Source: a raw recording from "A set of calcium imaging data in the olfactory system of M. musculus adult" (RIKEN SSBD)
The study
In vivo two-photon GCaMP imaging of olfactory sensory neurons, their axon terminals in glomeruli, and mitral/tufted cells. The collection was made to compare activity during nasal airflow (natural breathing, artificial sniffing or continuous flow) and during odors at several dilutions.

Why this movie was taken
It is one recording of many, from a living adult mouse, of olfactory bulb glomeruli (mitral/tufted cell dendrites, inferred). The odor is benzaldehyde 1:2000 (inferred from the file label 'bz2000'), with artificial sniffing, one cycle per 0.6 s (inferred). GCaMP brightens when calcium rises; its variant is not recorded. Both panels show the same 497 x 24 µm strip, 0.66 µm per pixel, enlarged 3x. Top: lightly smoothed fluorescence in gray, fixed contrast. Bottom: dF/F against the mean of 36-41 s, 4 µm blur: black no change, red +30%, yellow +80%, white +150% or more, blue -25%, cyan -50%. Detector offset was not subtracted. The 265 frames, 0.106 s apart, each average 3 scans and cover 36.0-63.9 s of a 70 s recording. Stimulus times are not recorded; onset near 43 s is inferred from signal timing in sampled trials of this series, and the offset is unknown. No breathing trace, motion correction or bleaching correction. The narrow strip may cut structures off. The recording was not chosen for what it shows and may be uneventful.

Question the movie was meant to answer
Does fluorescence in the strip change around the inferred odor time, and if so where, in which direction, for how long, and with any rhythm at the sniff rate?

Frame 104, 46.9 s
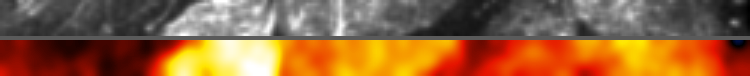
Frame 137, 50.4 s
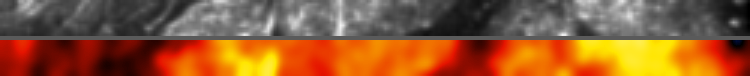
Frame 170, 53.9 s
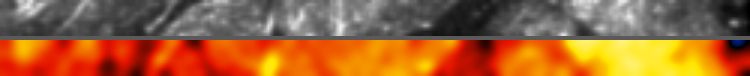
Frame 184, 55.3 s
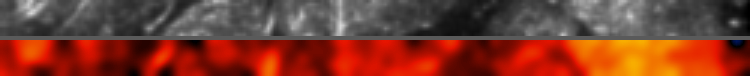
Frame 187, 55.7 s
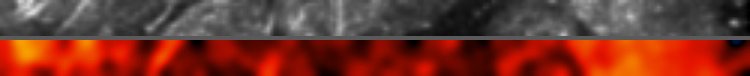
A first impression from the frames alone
The first glomerulus moves earlier in the 0.6 s cycle during and after the odor, while its neighbour keeps its pre-odor timing. Before the odor the first glomerulus hardly follows the cycle. During the response its tufts pulse about 0.1 s ahead of the neighbour, about 0.15-0.2 s ahead by 54 s, and about 0.2-0.3 s ahead in the pulses after 55.8 s. By then the two sides of the notch have opposite signs (yellow/red against blue at 55.9, 56.3 and 57.6 s). A clock imposed on the whole nose should not shift in one glomerulus only, so the drift is probably a change in receptor-specific drive, adaptation or local inhibition. Sniff-phase coding is known from other work. A progressive advance as the response wanes is less expected, because weaker drive usually means later firing. Sampling at 0.106 s limits the precision.

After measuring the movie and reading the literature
One glomerulus shifts earlier in the sniff cycle
In a single recording, one odor-processing unit in a mouse's brain pulsed about 50 thousandths of a second earlier in each sniff cycle as a benzaldehyde odor went on, and roughly 90 earlier still in four pulses after the odor apparently ended, while its immediate neighbour kept its original beat.

This is one glomerulus in one odor trial; no odor repeat, raw scan, terminal imaging or airflow trace is available, so the cause is untested.

Under artificial sniffing, airflow alone makes some olfactory bulb glomeruli pulse once per 0.6 s. The neighbour across the notch (G2) does so at a nearly constant time before, during and after benzaldehyde and serves as an internal clock. The first glomerulus (G1) hardly follows airflow before the odor (0.016 against 0.090 dF/F) but responds strongly to the odor.

The observation holds. G1 leads G2 by 97 [90,104] ms early in the odor, 144 [137,151] ms late, and 230 [199,258] ms in four later pulses. Both changes appear in 18 of 18 G1 tiles, against 14/28 and 12/28 in G2 (neighbouring tiles are not independent). The shape is an advance until about 49.4 s, a plateau to 54.8 s, a cycle without a peak, then a step. About half of the drift is earlier onset and half is reshaping of the pulse.

In the one control, an airflow step, G1's lead is the same early and late (-18 ms). Its rhythm is weaker there, and after the airflow step it is too weak to test the post-odor part.

A falling baseline, fixed indicator lag, saturation, motion and 3-scan averaging do not produce the shift. Calcium decay that speeds up could mimic 23-31 ms of the 47.

Several results narrow the claim. G4 advances in 24/24 tiles by +15 ms, and in 8/8 resolved tiles after the odor, so the effect is not private to G1. G3 drifts by +20 ms even in the airflow control, so shifts of that size are not specific to odor. The four late pulses may not be locked to the sniff clock: one fit window excludes 0.600 s. A mix of early odor drive and late flow drive describes G1 but not its edge. Adaptation, inhibition and odor lingering in the nose remain open.

The nearest paper I opened, PMC4672005, finds that adaptation over sniffs delays mitral/tufted responses by a few milliseconds, the opposite direction. Odor-evoked phase advance from baseline is known (PMC7378796), as are glomerulus-specific changes over inhalations (PMC8059884). What is left as new is the advance within one odor presentation and the earlier afterdischarge. The probable source paper, on phase coding, could not be opened and may show it. I score it moderate.

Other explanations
1. Falling baseline or fit: excluded. Constant-phase pulses on the falling envelope return 222-223 ms in the odor, 217-220 ms after. Under 2%.

2. Averaging of 3 scans: simulated at constant phase on the real envelope, with noise: 213, 214, 216, 221 ms (SD 3-10). It gives no advance. Under 2%. Choosing a 28 s excerpt cannot make a phase shift, but the narrow strip may cut off parts of G1. There is no depth projection.

3. Indicator or calcium kinetics: a fixed lag is excluded (tau 0-0.8 s leaves the lead unchanged). A lag that shortens as the response wanes gives 23-31 ms of false advance, so it could explain part of the +47 ms. Against: G2 falls by about half without shifting, G4 shifts at nearly constant amplitude. About 20% for most of the drift, under 5% for the post-odor step.

4. Saturation: over 1% of G1 pixels in only 6 frames, and the lead grows in later windows. Under 3%.

5. Motion: at most 0.5 display pixel, cycle-locked part 0.02-0.05 pixel. Under 2%.

6. Global clock or airflow change: G2 keeps its phase. Under 3%.

7. Odor transport in the nose: sorbed odor released at another part of the cycle. It predicts that odor-driven glomeruli shift while flow-driven ones do not, and G4's 8/8 post-odor tiles fit this. Against: G3 does not follow, and only G1 rebounds strongly. Sorption effects on inhalation coupling are proposed in print. About 25-30%, mainly for the post-odor pulses.

8. Out-of-focus light from G2: would pull G1 toward G2 as G1 fades, the opposite of what is seen.

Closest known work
Nearest: PMC4672005 (Sirotin 2015, opened). Mitral/tufted cell spikes over repeated sniffs, benzaldehyde among the odors. Same: timing tracked from early to later sniffs. Differs: adaptation delays excitatory responses by a median 4.1 ms (sharp ones 15.3 ms). Left as new here: an advance of about 47 ms in a glomerulus under fixed sniffing, and a further earlier phase after the odor.

PMC8059884 (opened passages): glutamate signals on mitral/tufted dendrites change over successive inhalations in glomerulus-specific ways, and some outlast the odor. The passages report amplitude and coherence, not phase drift.

PMC7378796 (opened passages): mitral cells use odor-evoked phase advance, citing Fukunaga 2012 and Igarashi 2012. Same direction; an advance from baseline, not a drift within or after an odor.

PMC6397952 (opened passages): some cells respond to falling concentration. Like the rebound; carried by spike count.

PMC6597857 (opened passages): artificial inhalation, mostly spaced single inhalations to limit adaptation.

PMC3027679, PMC3610170, PMC8474650, PMC12236928: opened passages on flow rate, habituation, adaptation and early-sniff coding; no drift of phase within a trial found.

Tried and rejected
Rejected as causes: baseline and fit, fixed indicator lag, saturation, motion, 3-scan averaging.

Results against or limiting my reading:
- G4 advances too: 24/24 tiles in the odor, 8/8 resolved tiles after it. Its region-level post-odor change is unresolved, +67 [-34,153] ms.
- G3 does not follow after the odor (2/8 tiles).
- In the airflow control, G3 tiles drift +20 ms in 12/14. A drift of 15-20 ms is therefore not specific to odor, so G4's +15 ms in the odor is weak evidence. G1's +48 ms is above that.
- In the control, the G1 post-stimulus phase is unresolved (3 tiles).
- The drift is not continuous: flat from 49.4 s.
- Shortening kinetics can mimic 23-31 ms.
- The two-component split disagrees between G1 and its edge.
- Free period of the post-odor G1 pulses: 0.614 s (0.590-0.637), but 0.633 s (0.612-0.654) in a shorter window, which excludes 0.600 s. Locking of the four pulses to the sniff clock is not proven, so their 'phase' may partly reflect a free-running burst.
- The post-odor lead depends on trend degree, 208-244 ms.

Not possible: phase at the raw scan rate. The left region was too weakly rhythmic in the odor (0.03-0.07).

